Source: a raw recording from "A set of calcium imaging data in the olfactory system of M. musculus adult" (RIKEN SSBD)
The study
The authors use in vivo two-photon GCaMP imaging of sensory neurons, their axon terminals in olfactory bulb glomeruli, and mitral/tufted cells, comparing activity during nasal airflow and during odors at several dilutions.

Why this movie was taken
It is one of many odor trials, not chosen for what it shows, and may be uneventful. A living, tracheotomized adult mouse expresses GCaMP3 (brighter when calcium rises) in mitral/tufted cells; dendrites in glomeruli are inferred. Valeraldehyde 1:100 (inferred from the label) is given for 12 s; onset near 55 s is inferred, not recorded. Artificial sniffing is inferred at one cycle per 0.6 s. Both panels show the same 509 x 24 µm strip, 0.66 µm per displayed pixel. Top: fluorescence, fixed contrast. Bottom: dF/F against the 48-53 s mean; black no change, red +30%, yellow +80%, white +150% or more, blue -25%, cyan -50%. The 264 frames, 0.106 s apart, each average 3 scans and cover 48.0-75.9 s of an 81 s recording. The dF/F is blurred by 4 µm, detector offset is not subtracted, and motion and bleaching are uncorrected.

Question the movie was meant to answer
Does fluorescence change around the odor exposure or with the sniff cycle, and if so where, when and in which direction?

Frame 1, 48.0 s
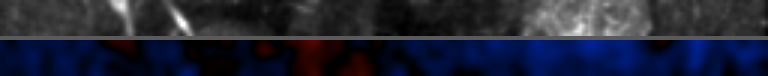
Mitral and tufted cells, the output neurons of the olfactory bulb, each send an apical dendrite into one glomerulus, where its tuft receives glutamate from axons of sensory neurons sharing one odorant receptor. Periglomerular and short-axon cells shape that input, so an odor can excite some glomerular channels and suppress others. Sensory neurons can also respond to airflow itself, so artificial sniffing may already drive a rhythm before valeraldehyde arrives. This trial asks what the odor adds to it or takes away.

GCaMP3 marks a densely packed, granular dendritic tuft about 85 µm across, the size of a glomerulus, with dimmer neuropil to either side that may include other glomeruli. Two bright tapering processes farther along are probably dendrites of labelled cells, perhaps with part of a soma. Resting brightness mixes expression, focus and calcium, so the brightest tuft need not be the most active.

The bulb is in its pre-odor state. The bright tuft sits modestly below its own 48-53 s mean, while a dim patch of neuropil between it and the processes sits slightly above. These small, opposite deviations could reflect sniff phase, spontaneous activity, noise or slight motion; one frame cannot separate them.

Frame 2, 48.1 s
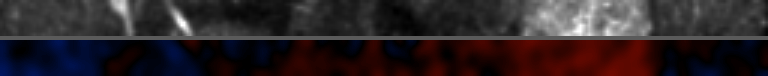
The bright tuft's GCaMP3 signal moves from below its own 48-53 s mean to above it within about 0.1 s, a swing of roughly 20% in total (about 9% below to 10% above) and well before the inferred odor onset. The rise fills the tuft almost uniformly and stops sharply at the border farther from the processes, while the neuropil beyond only returns to near its mean. On the other side it extends more weakly into dim neuropil, and tissue beyond the processes stays slightly low.

Such a shared rise would fit mitral and tufted dendrites receiving common glutamatergic input, probably from an airflow-driven volley of sensory axons, with calcium entering through NMDA receptors and voltage-gated channels. GCaMP3 can begin to brighten this quickly. However, a small focus shift could also brighten a densely labelled tuft as a block. One step cannot establish a sniff response; recurrence every 0.6 s, or five to six frames, would support it.

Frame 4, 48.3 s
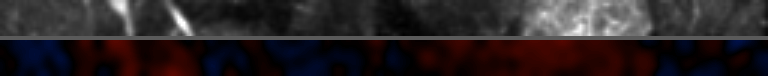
The bright tuft's pre-odor rise is brief. Its GCaMP3 signal climbs slightly further to a maximum at about 48.2 s, roughly 12% above its mean, then slips to about 6% above by 48.3 s. The dim neuropil on the side toward the processes rises and fades with it. If this is calcium, the glutamatergic drive has probably ended, and pumps and exchangers are clearing calcium from the dendrites as the indicator releases it.

The rise and partial fall fit within one 0.6 s sniff cycle. The fall is not too fast for GCaMP3: its total fluorescence has dropped only about 5%, and in other cells the indicator decays over roughly 0.2 s (PMC4630588). Tissue movement is therefore possible but not required.

The two bright processes go from slightly below their mean to roughly 5-10% above it as the tuft dims. A later sniff phase in other cells could do this, but so could movement or noise at this size. The next cycle should help decide.

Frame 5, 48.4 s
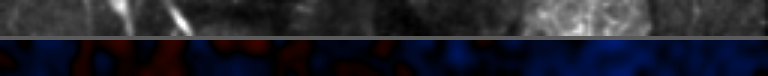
The bright tuft completes a rise and fall within about 0.4 s: its GCaMP3 signal drops from about 6% above its 48-53 s mean to about 6% below it, approaching its level at 48.0 s. Falling below the mean need not signify inhibition, because a mean taken over a rhythmic signal lies between its peaks and troughs.

If sensory axons deliver brief airflow-driven volleys, this would be the falling phase between them, as dendrites clear calcium. The speed is within reach of GCaMP3, provided the true calcium-free level lies well below the mean. Neuropil on both sides also dips, so the fall is not confined to one glomerulus. The tuft's texture and edge stay in place, so sideways movement explains little; a slight change of depth from breathing or heartbeat could still dim tissue broadly.

The two processes fall too, from roughly 5-10% above their mean to within about 5% of it, about one frame behind the tuft. Their small cycle may therefore be a delayed version of the tuft's. A new rise in the tuft near 48.7 s would fit the sniff period.

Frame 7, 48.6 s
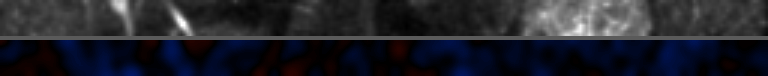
The tuft reaches the bottom of its swing and begins to recover. Its GCaMP3 signal falls further, to about 13% below its 48-53 s mean at 48.5 s, then returns almost to the mean by 48.6 s. If the signal is calcium, clearance has given way to fresh entry, probably as airflow-driven sensory axons begin to release glutamate again onto mitral and tufted dendrites.

The drop is deepest within the tuft and steps at its far border, as expected for one glomerular channel. Neuropil on both sides dims and recovers with it, more weakly. A fall of this size over three frames, followed by a quick rise, is compatible with GCaMP3, so the kinetics do not demand movement, although a small depth shift is not excluded. The low levels at 48.0 and 48.5 s roughly fit the sniff period, but the animal's own breathing could have a similar one.

The two processes are at their lowest only now, a few percent below their mean, when the tuft is already recovering. A whole-field depth change would be expected to move all of these structures together, so the delay favours separate rhythms in different cells.

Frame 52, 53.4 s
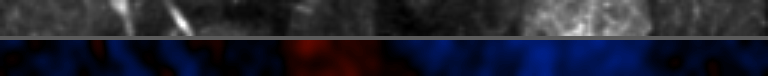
The bulb is still in its rhythmic pre-odor state. Bright-tuft GCaMP3 has cycled without a break since 48.6 s and again runs from trough (52.8 s) to peak (53.0 s, about 11% above its mean) and back to a trough at 53.3 s (about 14% below), much the swing seen near 48 s. Peak and trough fall about 4.8 s after the earlier ones, with eight complete cycles counted between, so the period is 0.6 s. That supports pacing by artificial sniffing. The neuropil on either side of the tuft cycles in step but at about half the size, and the two processes cycle by about 5%, roughly 0.1 s later. Sharp steps in size at the tuft's borders, and this delay, make a shared depth shift less likely than separate calcium rhythms.

As the tuft bottoms out, a dim, sharply bordered territory about 60 µm wide, nearer the processes, rises on average about 5% above its mean, locally 10-12%. It is probably another glomerulus, and it was also slightly high at 48.0 s. However, this territory has no visible 0.6 s cycle. Its few small rises come at varied phases of the tuft's rhythm, so they look sporadic, perhaps spontaneous activity, rather than inhibition timed opposite to the tuft.

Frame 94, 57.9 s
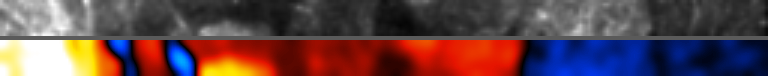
Mitral and tufted cells have moved into a new, glomerulus-specific state, probably driven by valeraldehyde. Excitation begins at 55.2 s, in step with the inferred odor onset, and is half-developed within about 0.2 s across several territories. At the end of the strip beyond the two processes, a sharply bordered territory about 60 µm wide reaches about 130-140% above baseline on average, much of it beyond 150%. A dome-shaped territory beside the processes, faintly visible before, rises to about 50-80%, one bordering the bright tuft to about 20-40%, and the dim territory between them, so far almost silent, about 20-25%. Sensory axons tuned to the odor are probably releasing enough glutamate to keep dendritic calcium high between sniffs.

Suppression comes later. The process nearer the end territory first brightens with it, by about 20% at 55.4-56.0 s, then falls below baseline from 56.8 s. The other hardly rises and falls from 56.1 s. By 57.9 s they are roughly 23 and 36% down and look thin. A lag of about 1 s or more after excitation, different for each process, suggests inhibition or loss of tonic drive in individual cells rather than one depth shift. Some of the first brightening is spill from excited neuropil.

The bright tuft still cycles, but its peaks sink over about 2 s from 9% above its mean to 6% below, with troughs about 24% below. Periglomerular or short-axon inhibition, or weaker sensory input, could lower it.

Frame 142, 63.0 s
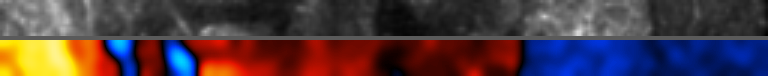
Odor-excited mitral and tufted cells are settling to a lower but still raised calcium level, with valeraldehyde probably still flowing. The territory at the end of the strip slides from about 135% above baseline, mostly between 59 and 61 s, and now runs from roughly 90 to 110% through each cycle. Its 0.6 s modulation has become plainer as the plateau sinks. The dome beside the processes now runs from roughly 35 to 60%, and the territory bordering the bright tuft from about 5 to 23%. At comparable cycle phases all three are weaker, so sniff timing alone does not explain the loss.

Receptor-neuron adaptation is a likely cause. In anesthetized mice, glomeruli habituated by a long odor still respond to direct stimulation of the olfactory nerve, which points to the periphery (PMC4585128). GABAergic feedback and bleaching may add to it.

The processes have reached a plateau about 36 and 43% below baseline, and their own small 0.6 s cycle has almost gone. A loss of rhythm along with brightness fits cells that have fallen silent.

The bright tuft still cycles below its mean, roughly 8% down at 62.4-62.5 s and 26% at 62.9 s. The end territory is highest about 0.2 s later, around 62.6-62.7 s, suggesting its own timing.

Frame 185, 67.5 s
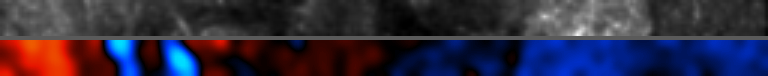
Mitral and tufted cells in the odor-excited glomeruli are losing their sustained drive, probably because valeraldehyde is ending. Until then adaptation had continued slowly: the end territory's cycle sank from roughly 85-110% above baseline near 63 s to 70-95% by 66.9 s. From about 67.0 s it falls steadily to about 30% by 67.5 s, while the dome drops from about 35-45% to near baseline. With sensory axons presumably releasing less glutamate, pumps and exchangers can outpace calcium entry; a half-fall in about 0.4 s suits GCaMP3. The timing also supports a 12 s exposure starting near 55 s.

The bright tuft keeps cycling (trough 67.1 s, peak 67.3 s), its peak now at baseline rather than 5-7% below. It rises while the end territory falls, so shared motion or bleaching is an unlikely cause of the loss. Partial release from inhibition is possible, but one cycle is weak evidence. The two processes stay about 45% down, slightly lower than before, arguing against a focus change during the fall. Whatever suppresses them outlasts the start of the excitation's decline.

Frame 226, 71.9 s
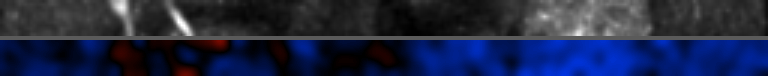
Mitral and tufted cells have largely returned to their pre-odor pattern, as expected if valeraldehyde has cleared and sensory axons have stopped their odor-driven glutamate release. GCaMP3 in the end territory reaches baseline by about 68.5 s and then settles about 5% below it; the dome settles about 8% below. The slight deficits could be bleaching, a small residual shift of the tissue or after-inhibition.

The suppressed processes recover next, once excitation has nearly gone. The one beside the dome regains half its loss by 68.6 s and almost all by 70 s. The one nearer the end territory follows about a second later, half by 69.8 s and fully by 71 s. Both climb in steps about 0.6 s apart, near 68.6, 69.2 and 69.8 s, rather than smoothly. That is what calcium would do if each sniff again excites cells freed from suppression, and it fits GABAergic inhibition, or lost sensory drive, lifting from rhythmically driven cells. Their separate timing makes a single depth change unlikely, although odor-locked movement is not wholly excluded.

The bright tuft still cycles at about 0.6 s (troughs 71.3 and 72.0 s, peak 71.6 s). Its peak returns to about 5% above baseline, but troughs stay about 20% below, so release from odor-evoked inhibition is only partial, or slow bleaching or drift offsets it.

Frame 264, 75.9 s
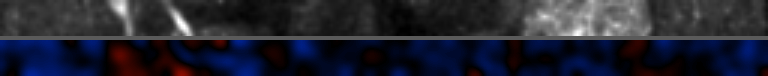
Mitral and tufted cells are now in an airflow-only state, with no visible trace of the odor response. GCaMP3 in the end territory and the dome lies about 5-10% below baseline. One process stays about 5% above baseline; the other, beside the dome, averages several percent below it. Both are far from their odor-time loss and cycle again, so excitation and suppression were both reversible. The processes' sustained recovery makes bleaching a poor explanation for their loss.

The bright tuft still cycles. It falls from near baseline at 75.3 s to roughly 20% below at 75.6 s, then regains baseline by 75.8 s. Its rhythm has kept a period of 0.600 s from 48 s onward. Such precision favours artificial sniffing over the animal's own breathing as the pacemaker. Suction could also move tissue, but the cycle is large in the tuft, about half as strong in its neighbours and almost absent from the dim territory nearer the processes, with sharp steps between. Calcium driven glomerulus by glomerulus explains that pattern better than a shared movement.

The tuft's peak and trough sit about 8-10% lower than before odor, so modest bleaching, drift or lingering inhibition remains.

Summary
Mitral and tufted cells receive glutamate from sensory axons in single glomeruli, while local interneurons can suppress them. Before odor, the bright tuft's GCaMP3 signal cycled by about 12% either side of its mean every 0.6 s, probably through airflow-driven input. Its neighbours cycled about half as much, the two processes about 5% and roughly 0.1 s later, and a dim territory between them hardly at all.

At 55.2 s several territories rose together: the end territory to about 135% above baseline, the dome to 50-80%, the territory bordering the tuft to 20-40% and the dim territory to about 20-25%. Suppression followed. One process fell from 56.1 s; the other first brightened, then fell below baseline from 56.8 s. Both reached a plateau about 35-45% down. The tuft kept cycling at a lower level. Excitation then declined slowly throughout the odor, probably mainly by receptor-neuron adaptation.

From about 67.0 s excitation collapsed, reaching baseline by about 68.5 s. The processes recovered afterwards, in sniff-spaced steps, one by about 70 s and the other by 71 s. By 75.9 s only airflow-like cycling and deficits of about 5-10% remained.

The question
The movie answers clearly for odor and well for the 0.6 s cycle. GCaMP3 rises in the end territory, dome and dim territory and, more weakly, beside the tuft from 55.2 to about 67 s, matching 12 s of odor. The two processes fall with a delay (57.9, 63.0, 67.5 s) and recover (71.9, 75.9 s). The tuft's decrease is partly reversible; the rest may be bleaching or drift. The same excitation and tuft decrease recur in three repeat trials.

Tuft fluorescence cycles before, during and after odor (lows at 48.5 and 53.3 s). The period is 0.600 s here and in the repeats, which points to the sniff pump rather than the animal's breathing. Sideways movement of the tuft at this rhythm is under 0.1 µm, and cycle size steps at glomerular borders, so calcium is the better explanation; a contribution from depth movement cannot be excluded. No sniff timing was recorded, and without a blank trial odor specificity is unproven.

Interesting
1. The end territory's 0.6 s modulation grows as its plateau sinks, from about 5% of its fluorescence at 56-58 s to about 8% after 62 s. Adapting axons may no longer keep calcium high between sniffs, or the indicator may leave saturation. Confidence is moderate. Test with lower concentrations and altered sniff rates.

2. The processes lose most of their brightness over surrounding tissue while nearby excitation persists. In one repeat trial the process beside the dome stayed bright, dipping only briefly, although the other dimmed as usual. A common focus change cannot do that, so suppression is probably cell-specific. It could be GABAergic, or a loss of tonic sensory drive: in other work suppressed calcium in these cells nearly always accompanied reduced glutamate (PMC8059884). Confidence in suppression is high, in its cause low. Test with simultaneous glutamate imaging and local GABA-A block.

3. During odor the tuft's cycle peaks and bottoms about 0.1 s earlier than before, and its timing returns afterwards; all three repeats agree. Odor-evoked inhibition may cut each airflow response short, or the drive may arrive earlier. Confidence in the shift is moderate, because it is about one frame, and in its cause low. Test with faster imaging, recorded sniff phase, and stopping nasal airflow.

